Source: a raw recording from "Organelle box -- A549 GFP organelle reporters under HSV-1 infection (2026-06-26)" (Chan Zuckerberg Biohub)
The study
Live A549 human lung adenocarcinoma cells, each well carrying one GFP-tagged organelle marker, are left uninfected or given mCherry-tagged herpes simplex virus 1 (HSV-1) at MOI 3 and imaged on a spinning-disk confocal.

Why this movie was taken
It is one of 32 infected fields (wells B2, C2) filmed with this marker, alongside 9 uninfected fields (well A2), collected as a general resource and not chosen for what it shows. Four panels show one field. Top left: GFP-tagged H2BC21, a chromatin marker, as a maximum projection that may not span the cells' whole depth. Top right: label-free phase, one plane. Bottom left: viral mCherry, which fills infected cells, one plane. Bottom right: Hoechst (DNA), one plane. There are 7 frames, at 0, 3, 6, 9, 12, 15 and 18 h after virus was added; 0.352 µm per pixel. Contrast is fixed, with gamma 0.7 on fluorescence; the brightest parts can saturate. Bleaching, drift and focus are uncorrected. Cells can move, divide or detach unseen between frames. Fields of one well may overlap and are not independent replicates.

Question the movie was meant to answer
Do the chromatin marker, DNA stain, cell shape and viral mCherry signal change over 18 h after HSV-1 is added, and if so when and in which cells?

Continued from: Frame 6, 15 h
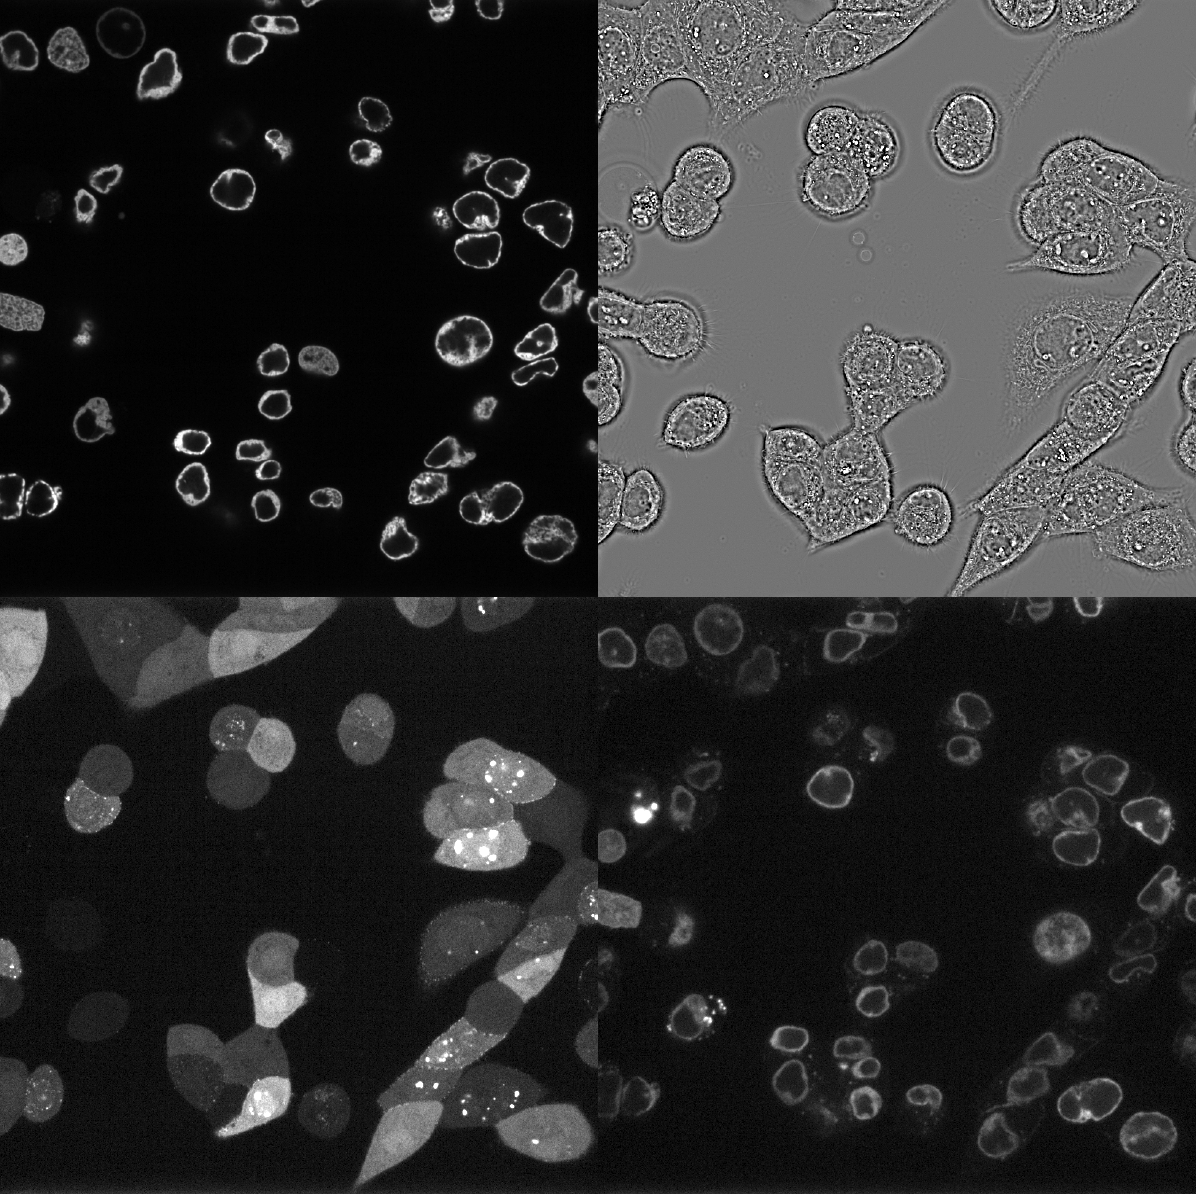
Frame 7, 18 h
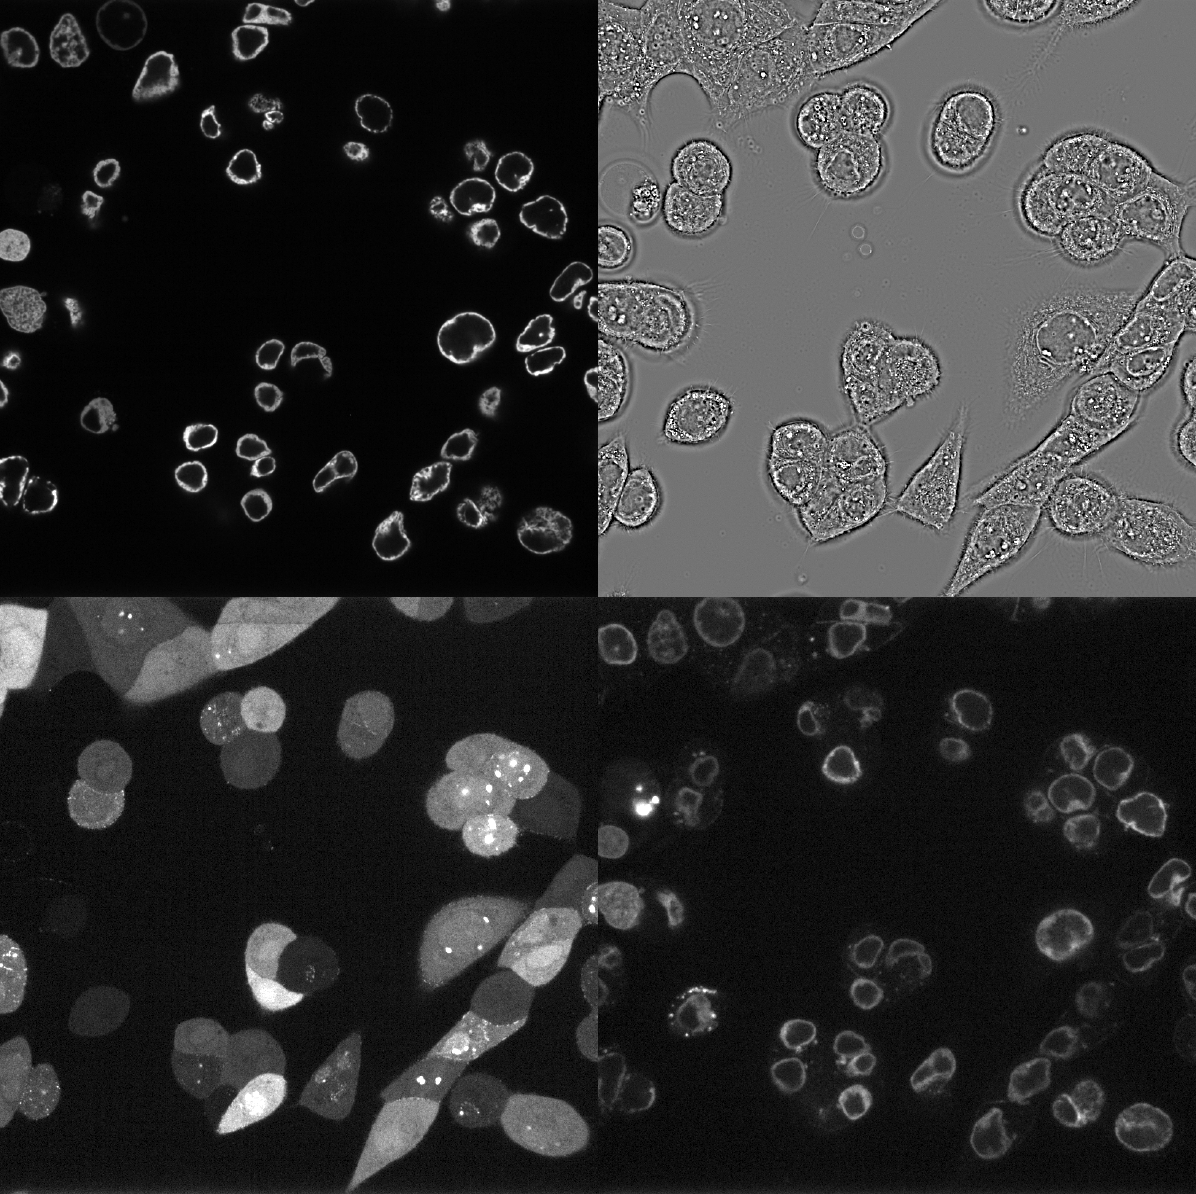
HSV-1 has now reached nearly every cell in the field. The last contracted central cell, still full of chromatin at 15 h, now has H2B and Hoechst pressed into a crescent around a cavity, with faint mCherry and a few puncta. It was therefore lagging. Cavity and faint signal arrived in the same interval, so their order is unresolved here. One upper-left nucleus breaks into many small holes rather than one cavity as mCherry rises. Two left-edge nuclei, one previously elongated and one round, keep full chromatin without mCherry filling their cells. Faint mCherry specks dot both cells' margins, perhaps bound viral particles, so they may be exposed and late, or resistant, rather than unexposed.

The large central-right cell brightens further, its mCherry foci enlarge and its inner H2B clumps thin to a rim. Hoechst, which filled that nucleus at 15 h, is now also concentrated at the rim, consistent with continued compartment growth.

Shape remains reversible: the round lower-central cell has re-spread into a wedge despite a bilobed, cavitated nucleus and brighter mCherry, while a bright cell in the right cluster and a lower-right cell have rounded, their nuclei shrinking. Sharp mCherry boundaries persist between many touching cells, including a seam in the upper pair, which argues against widespread fusion.

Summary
HSV-1 replicates in the nucleus, and the host's H2B-tagged chromatin shows how far it has taken that space over. At 0 h these A549 cells were mostly flat, with textured nuclei and no mCherry. By 3 h some had rounded, still without mCherry. By 6 h a subset of nuclei had opened large cavities, probably viral replication compartments, with H2B and Hoechst displaced to rims and septa; faint mCherry appeared mostly in these cells, but about a third of cavitated nuclei lacked it. By 9 h many compartments had apparently merged and mCherry had risen sharply, with bright foci in some cells. A later group cavitated by 12 h, and its mCherry strengthened by 15 h. By 18 h nearly every nucleus was ringed or distorted, while two left-edge nuclei kept full chromatin, their cells showing mCherry only as specks at the margin. Cells contracted, clustered and sometimes re-spread, but most stayed attached, so nuclear takeover did not require immediate cell loss.

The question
The movie, read with uninfected fields, largely answers yes. Chromatin reorganizes from 6 h in the early group and 9–15 h in later cells, with a last central nucleus changing at 18 h; Hoechst usually follows the same rims. Hoechst also dims overall, but it does so in uninfected fields too, so that fading is not viral. mCherry is absent at 0 and 3 h, faint at 6 h and strong in many cells by 9 h, and it rises mainly in remodelled cells. In the large central-right cell and two left cells, cavitation (12 h) precedes clear mCherry (15 h). Shape changes from 3 h: cell-covered area falls from about 69% of the field at 3 h to 59% at 6 h and 49% at 18 h, while three uninfected fields spread and kept dividing. No clear mitosis is seen here. Contraction is therefore probably viral, but it does not follow the reporter cell by cell, because cells round before detectable mCherry and infected cells can re-spread. Three-hour gaps blur the order of events, and tracking is uncertain early on.

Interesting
1. Infection came in staggered waves, which I am confident of. In other work the onset of HSV-1 gene expression varies by more than 3 h between cells under a common protocol (PMC5671993), so the late group could reflect slow or variable onset, antiviral defence, or spread from early cells. The mCherry specks at the margins of the large central-right cell at 12 h, before it filled, and of the two left-edge cells at 18 h would fit particles arriving from neighbours, but this is a guess. A single-cycle, gH-deficient virus should remove late infections if they come from spread.

2. Infected cells regained spread shapes: one at the lower right by 9 h, and the lower-central cell by 18 h despite a cavitated nucleus. Rounding may therefore be a reversible change in adhesion or contractility. I am fairly sure of the re-spreading, less so of its cause. Faster imaging with adhesion and actin markers, plus myosin inhibition, would test this.

3. At 12–15 h the large central-right nucleus retains Hoechst across the interior that H2B is vacating; by 18 h Hoechst too is concentrated at the rim. The retained signal could be viral DNA poor in tagged H2B, or host DNA above or below the cavity, and confidence is low because the panels sample different depths. Matched z-stacks with labelling of viral genomes and ICP8 would distinguish these.

